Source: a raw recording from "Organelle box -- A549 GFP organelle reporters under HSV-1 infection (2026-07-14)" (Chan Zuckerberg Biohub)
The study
Live A549 human lung adenocarcinoma cells, each well carrying one GFP-tagged organelle marker, are left uninfected or infected with mCherry-tagged herpes simplex virus 1 (MOI 3) and imaged on a spinning-disk confocal every 3 h. The collection allows organelle reporters to be compared with and without infection.

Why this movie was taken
It is one of 18 uninfected control fields for this marker (well B3). Top left: GFP, labelled ATG101 (autophagosome formation sites); the name is doubtful, as the pattern matches EDC4 (P-bodies) on other plates and two lines may have been swapped. Top right: label-free phase, one plane. Bottom left: viral mCherry channel, one plane; no virus was added here. Bottom right: Hoechst (DNA), one plane. Seven frames, at 0, 3, 6, 9, 12, 15 and 18 h after virus was added to the infected wells; 0.351 µm per pixel. GFP is a maximum projection that may not span the cells' whole depth. Fluorescence is shown with gamma 0.7 and fixed contrast; the brightest parts can saturate. Bleaching, drift and focus are uncorrected. Cells can move, divide or detach unseen between frames.

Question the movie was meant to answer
Without infection, how do the GFP marker's distribution and brightness, the cells and their nuclei look over 18 h, as a baseline for infected wells?

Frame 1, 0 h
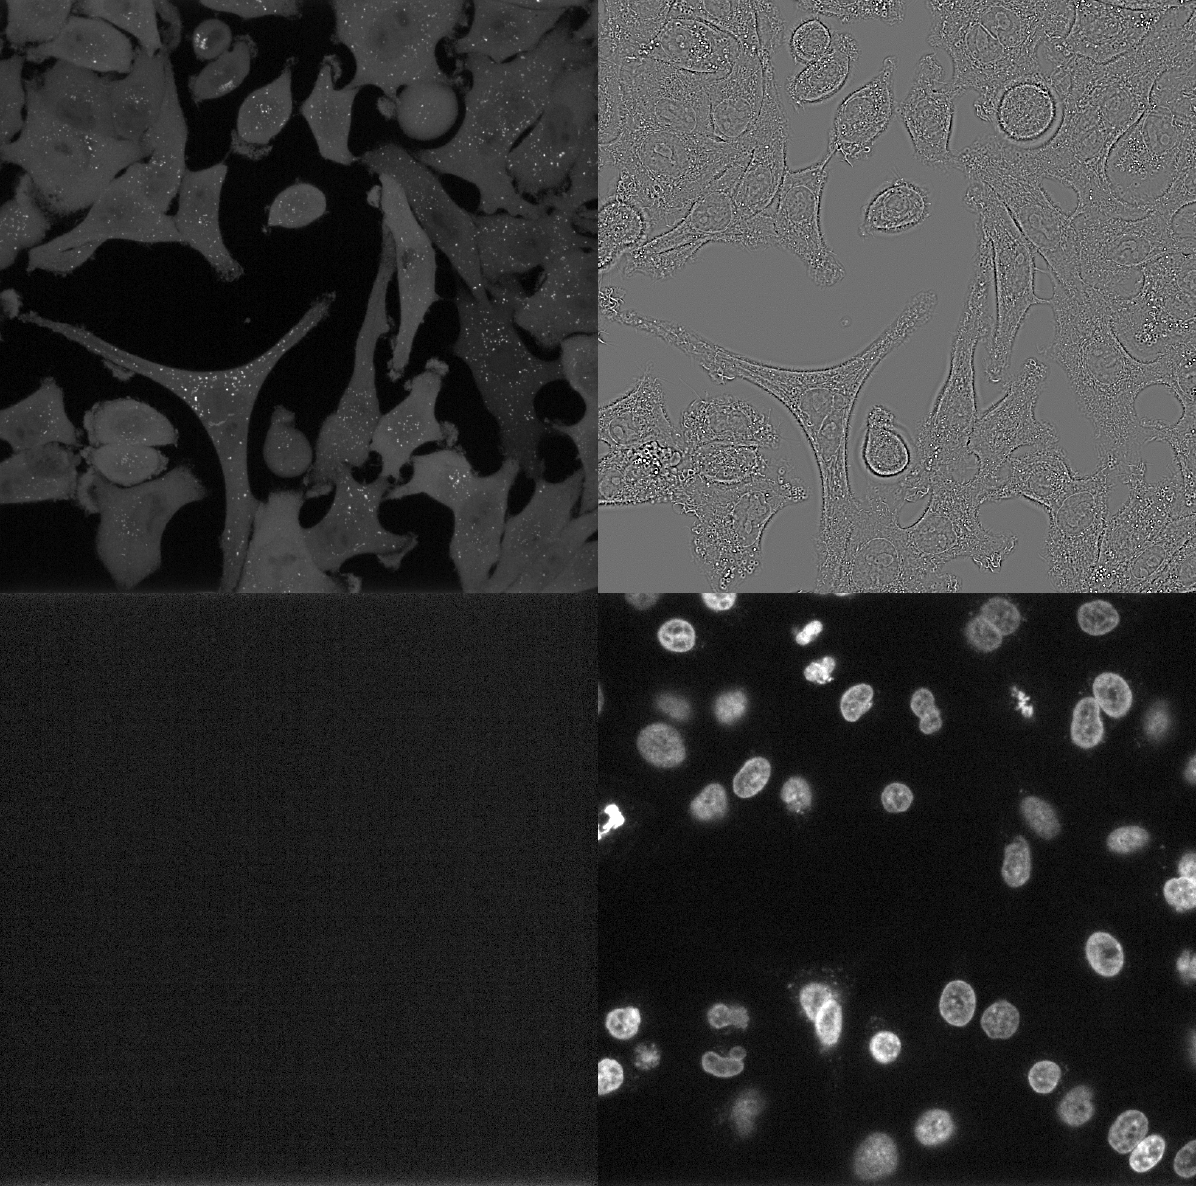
A549 cells, an epithelial-like lung adenocarcinoma line, are growing here as an unfinished monolayer: spread cells press together around an open gap, and some stretch long protrusions along its edge. In each cell the GFP-tagged protein divides between a diffuse cytoplasmic pool, dimmer over many nuclei, and small compact puncta that vary in number from cell to cell. If the tag is ATG101, part of the ULK1 complex that starts autophagy, puncta would mark forming autophagosomes, usually few in fed cells. If it is EDC4, they would be P-bodies, condensates of untranslated mRNA and decapping factors, typically 3–9 per mammalian cell (PMC3534667). Many cells here hold more dots than that, so number alone cannot decide.

The population is cycling. One rounded cell has condensed chromosomes and no nuclear outline, so it is in mitosis; its GFP is mostly diffuse but about half a dozen bright dots remain. A second rounded cell, at the left edge, has heavily condensed chromatin and still holds a cluster of bright puncta. P-bodies disappear around nuclear envelope breakdown in U2OS cells (PMC3534667), so these leftover dots fit that only partly. Most other nuclei are smooth interphase ovals, but some are lobed, and the large three-armed cell appears binucleate, as is common in such cancer lines. Two small neighbouring cells with clumpy, bright chromatin, each with a dense patch of puncta beside it, may be recent daughters or dying cells.

The viral mCherry channel is empty, as expected. The series will test how stable this state stays without HSV-1.

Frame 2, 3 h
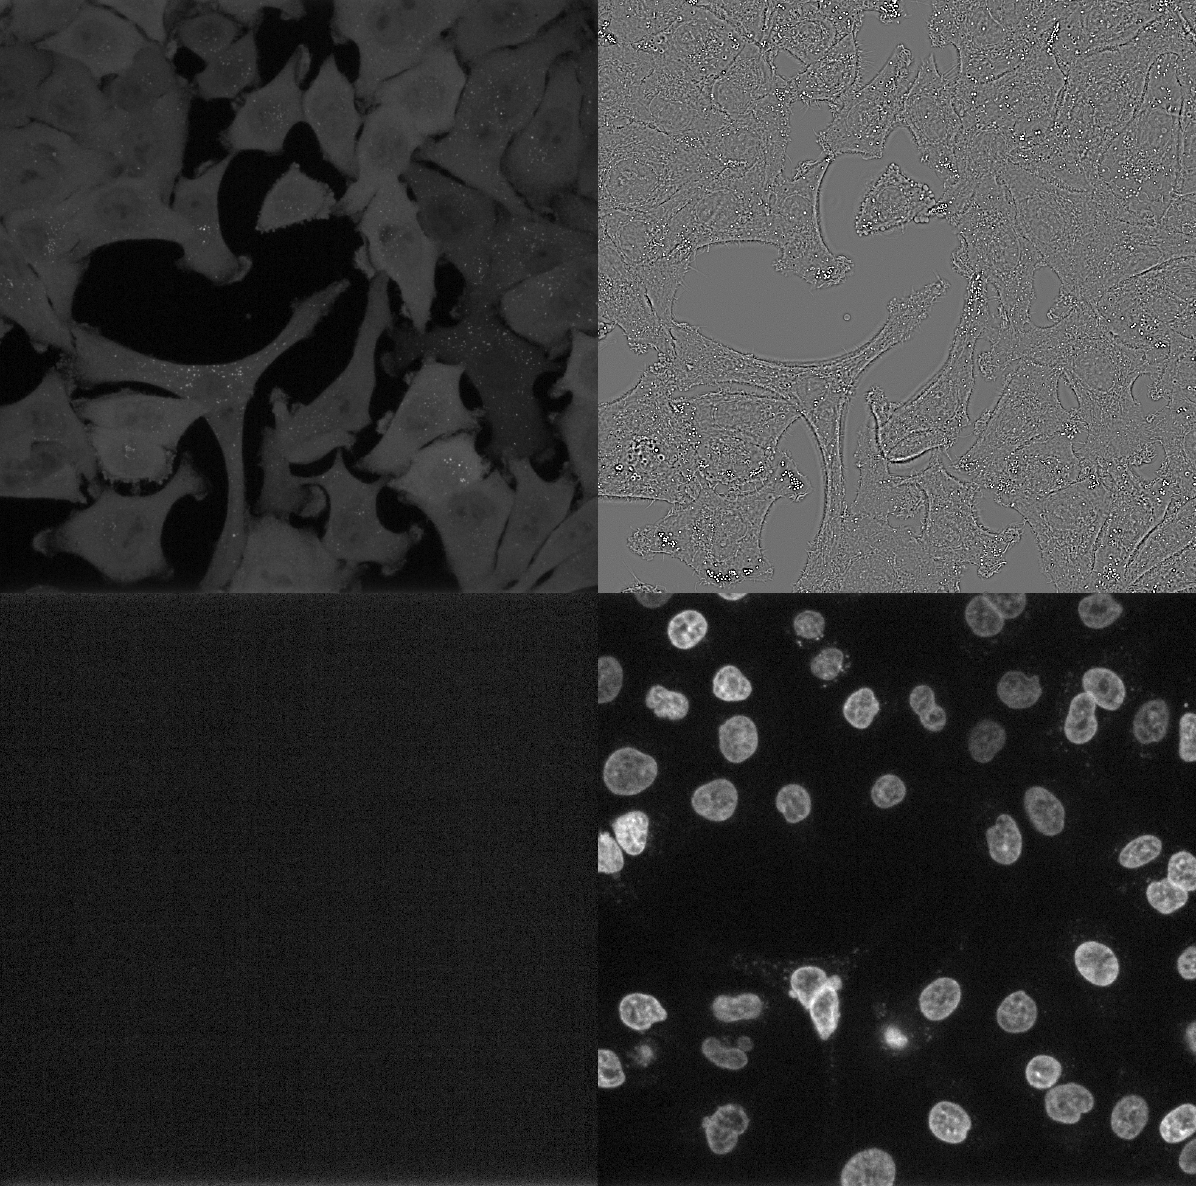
The monolayer is spreading and flattening as cells finish dividing. The mitotic cell has been replaced by two smooth, dim interphase nuclei lying apart, almost certainly its daughters, so it completed mitosis and re-formed its nuclei within 3 h. A rounded cell with very condensed chromatin at the left edge has likewise probably given two nuclei. The small clumpy pair now has rounder, evenly stained nuclei in spread cells, so they were most likely recent daughters rather than dying cells. One rounded cell's nucleus has become a small, blurred bright mass, perhaps condensing in death, but this is unresolved.

The lone cell in the gap now has a ruffled edge, and its neighbours have advanced, narrowing the gap. Most cells show dimmer diffuse GFP and fewer visible puncta, though the three-armed cell keeps many. Puncta may be dissolving as cells recover from handling, a guess that suits P-bodies, but thinning cells, bleaching or focus could contribute. The mCherry channel remains empty, so this shift occurs without virus.

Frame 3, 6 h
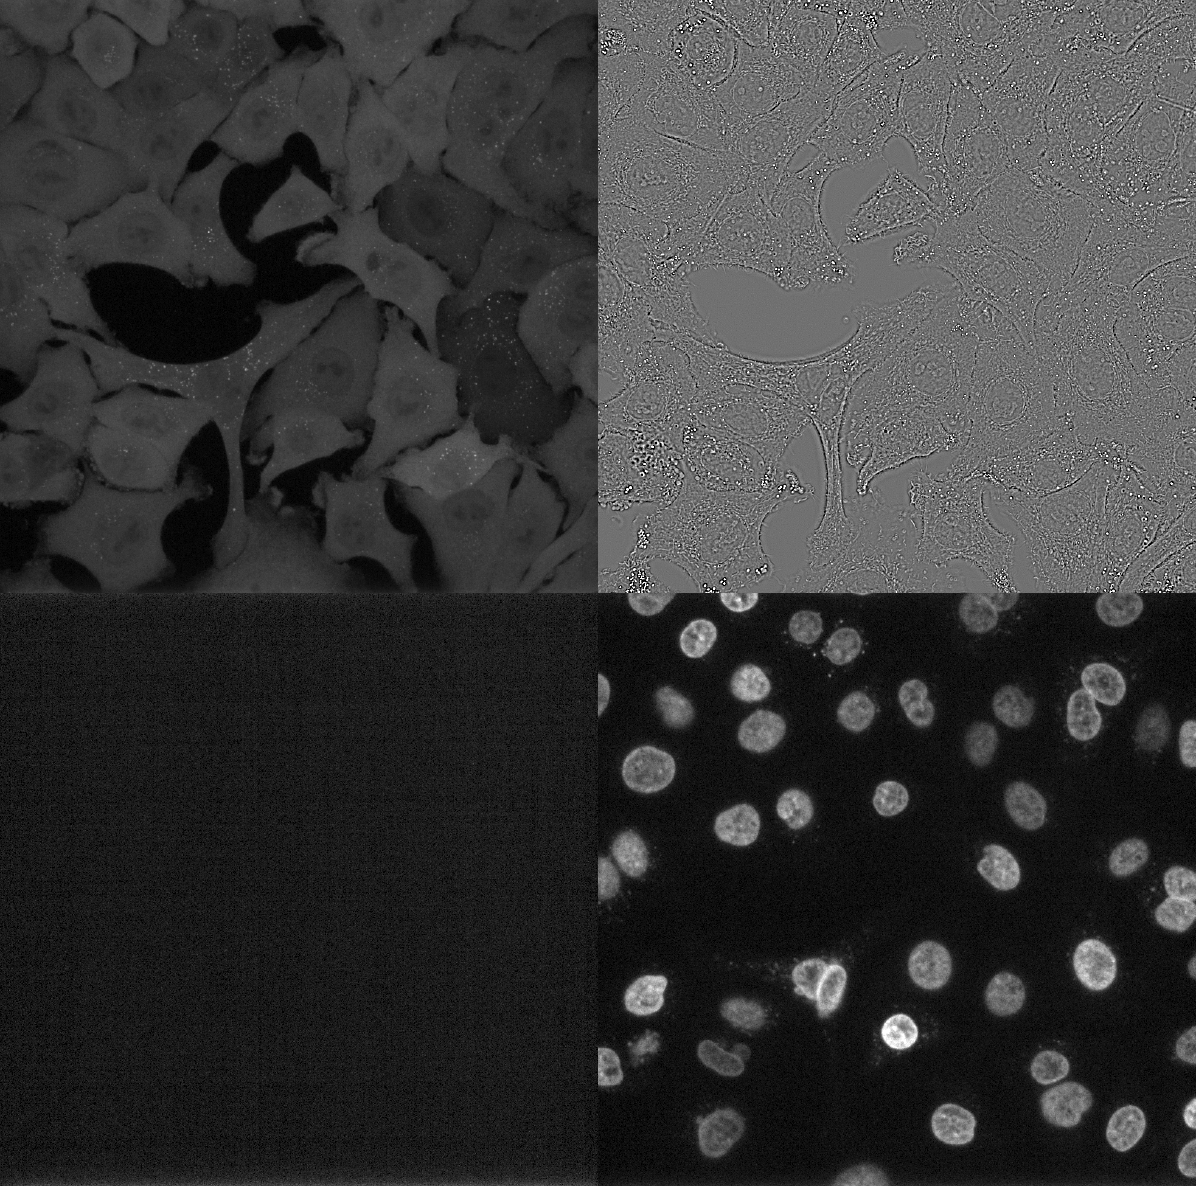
The monolayer is closing its gap by spreading and crawling. The cell beside the three-armed cell has flattened into the space along that cell's arm, and its nucleus now looks larger. A lobe from the opposite side of the gap has reached the arm, nearly splitting the opening in two. No mitotic figure is clear, so spreading, probably driven by actin-rich protrusions into free space, explains most of the closure.

The nucleus I suspected of condensing in death is now round and smooth, with dark nucleoli, in a spread cell. It was probably blurred by lying above the focal plane. A ragged, faint Hoechst mass in a heavily vacuolated cell persists and may mark real degeneration.

GFP puncta have not continued to fade: the three-armed cell keeps many, and a dim neighbour across the gap is richly dotted. Puncta number therefore does not simply follow the diffuse pool, suggesting cell-to-cell differences in assembly. The mCherry channel remains empty.

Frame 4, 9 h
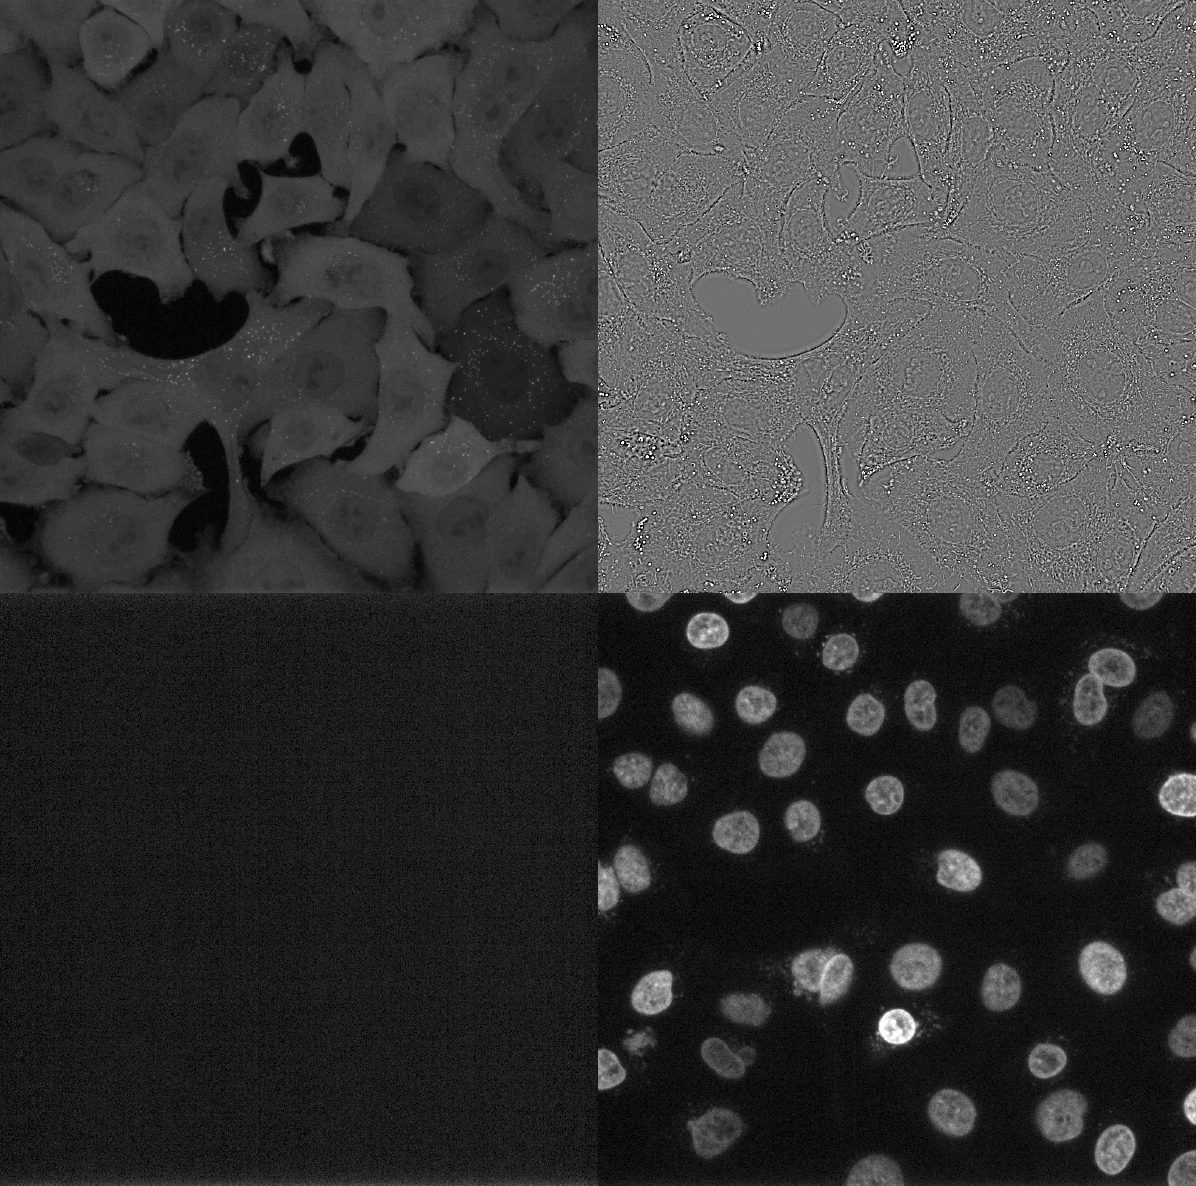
The monolayer continues to close its gap while still cycling: the cell with one large nucleus near the left edge has become two adjacent cells with smaller, similar nuclei. It almost certainly passed through mitosis unseen and re-formed both nuclei within 3 h, so division now adds cells as well as spreading.

Most of the closure still comes from movement. The cell that ruffled across the gap has broadened into it, carrying its nucleus along by about one nuclear width, while the three-armed cell has widened its arm into a sheet that meets it. The formerly lone cell now touches neighbours, leaving small pockets around it. One bilobed nucleus has become less constricted, perhaps as its cell's shape and tension changed.

The three-armed cell and its dim, richly dotted neighbour keep their puncta, so these assemblies persist without virus, although individual dots cannot be followed. The vacuolated cell's ragged DNA remains, but its vacuolated area looks smaller. The mCherry channel stays empty.

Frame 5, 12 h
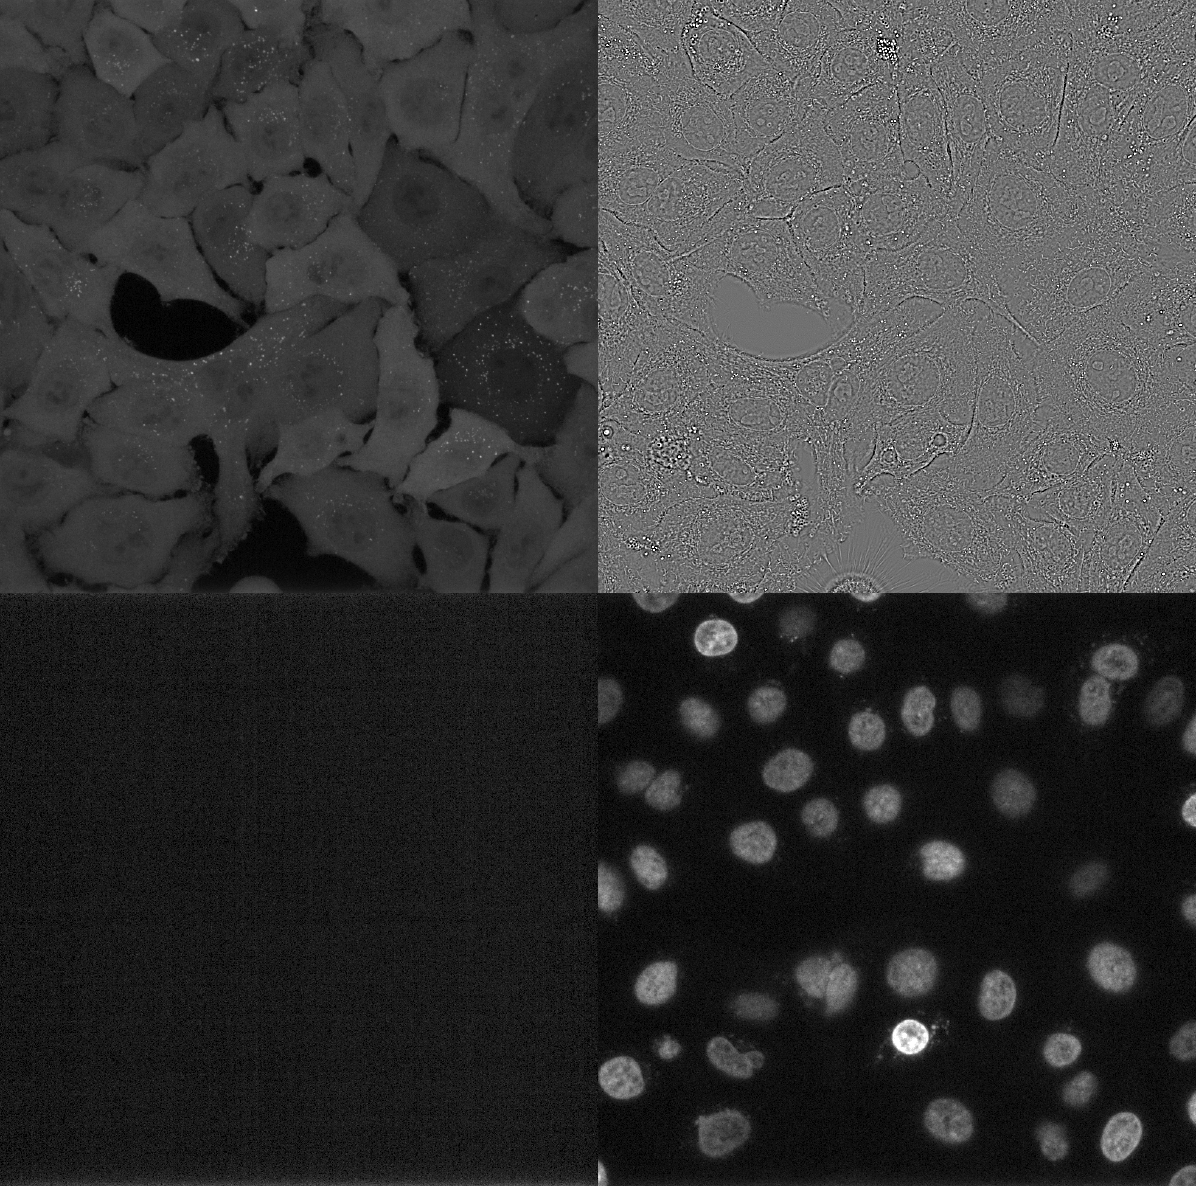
The monolayer keeps closing its gaps while single cells briefly give up their spread area. At the lower edge, a flat cell has pulled into a rounded body, baring substrate and leaving radiating fibres, probably retraction fibres still anchored at old adhesions. This is typical of mitotic rounding, when cells dismantle most focal adhesions and stiffen their cortex. Its DNA is not visible in the field, so detachment or death remains possible.

One large nucleus in the lower right has been replaced by two smaller ones in separate cells, another division almost certainly completed unseen. Meanwhile the pockets around the formerly lone cell have nearly sealed and the main gap has shrunk slightly as its borders advanced.

Bright GFP puncta are slightly denser than at 9 h, by about 15%, and the three-armed cell keeps its own. Yet their density across the sheet is still only about a third of that at 0 h, so the early loss has largely lasted rather than reversed. The softer nuclei suggest a focus shift that could alter dot visibility, so the small rise is uncertain. The ragged Hoechst mass is smaller and more compact, supporting degenerating DNA. The mCherry channel remains empty.

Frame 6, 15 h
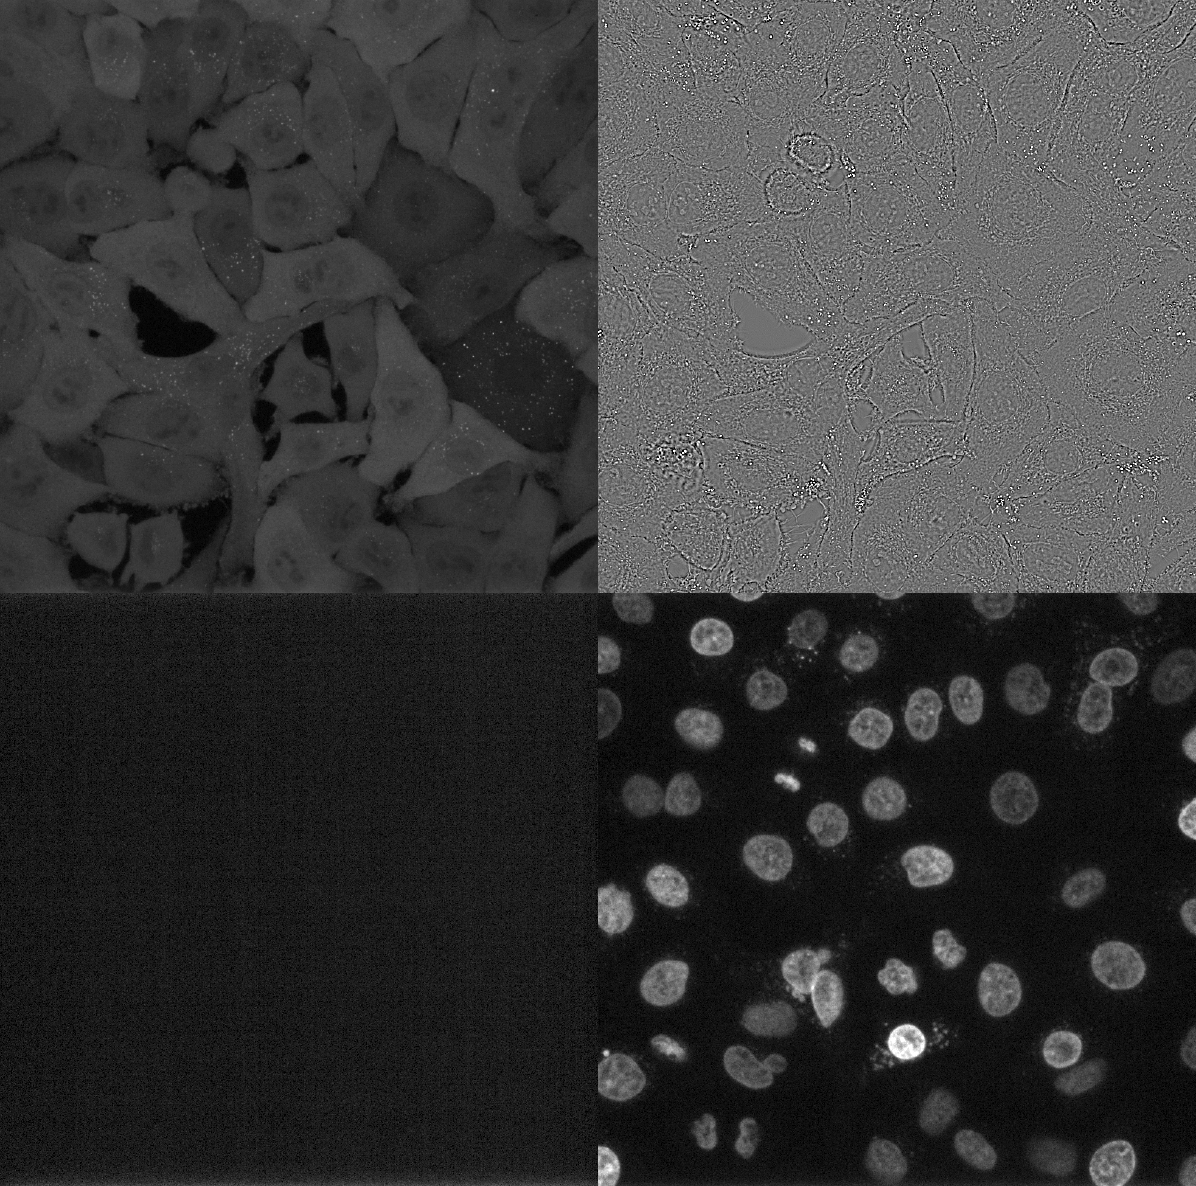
The monolayer is in a burst of division, caught at successive stages of mitotic exit. In the upper left, one large interphase nucleus has been replaced by two compact chromatin masses in adjoining rounded cells: late anaphase or telophase, with chromosomes segregated but not decondensed. Their GFP is diffuse with at most a few faint dots. Their parent had few bright puncta at 12 h, so the loss was small; it fits P-bodies, which re-form only after the nuclear envelope does (PMC3534667), though the mitotic cells at 0 h kept some bright dots. Near the centre and lower left, single nuclei have given way to paired small, lumpy ones, so those daughters have probably re-formed nuclei but not fully re-expanded them. Their small cells leave new gaps, while the original gap keeps shrinking.

Spread cells have covered the lower gap, including where the rounded cell sat; it may have divided, but its descendants are ambiguous. The ragged Hoechst mass is now larger and elongated, weakening my reading of progressive degeneration. Puncta look sparser in several interphase cells but persist in the three-armed cell and its dim neighbour. The mCherry channel remains empty.

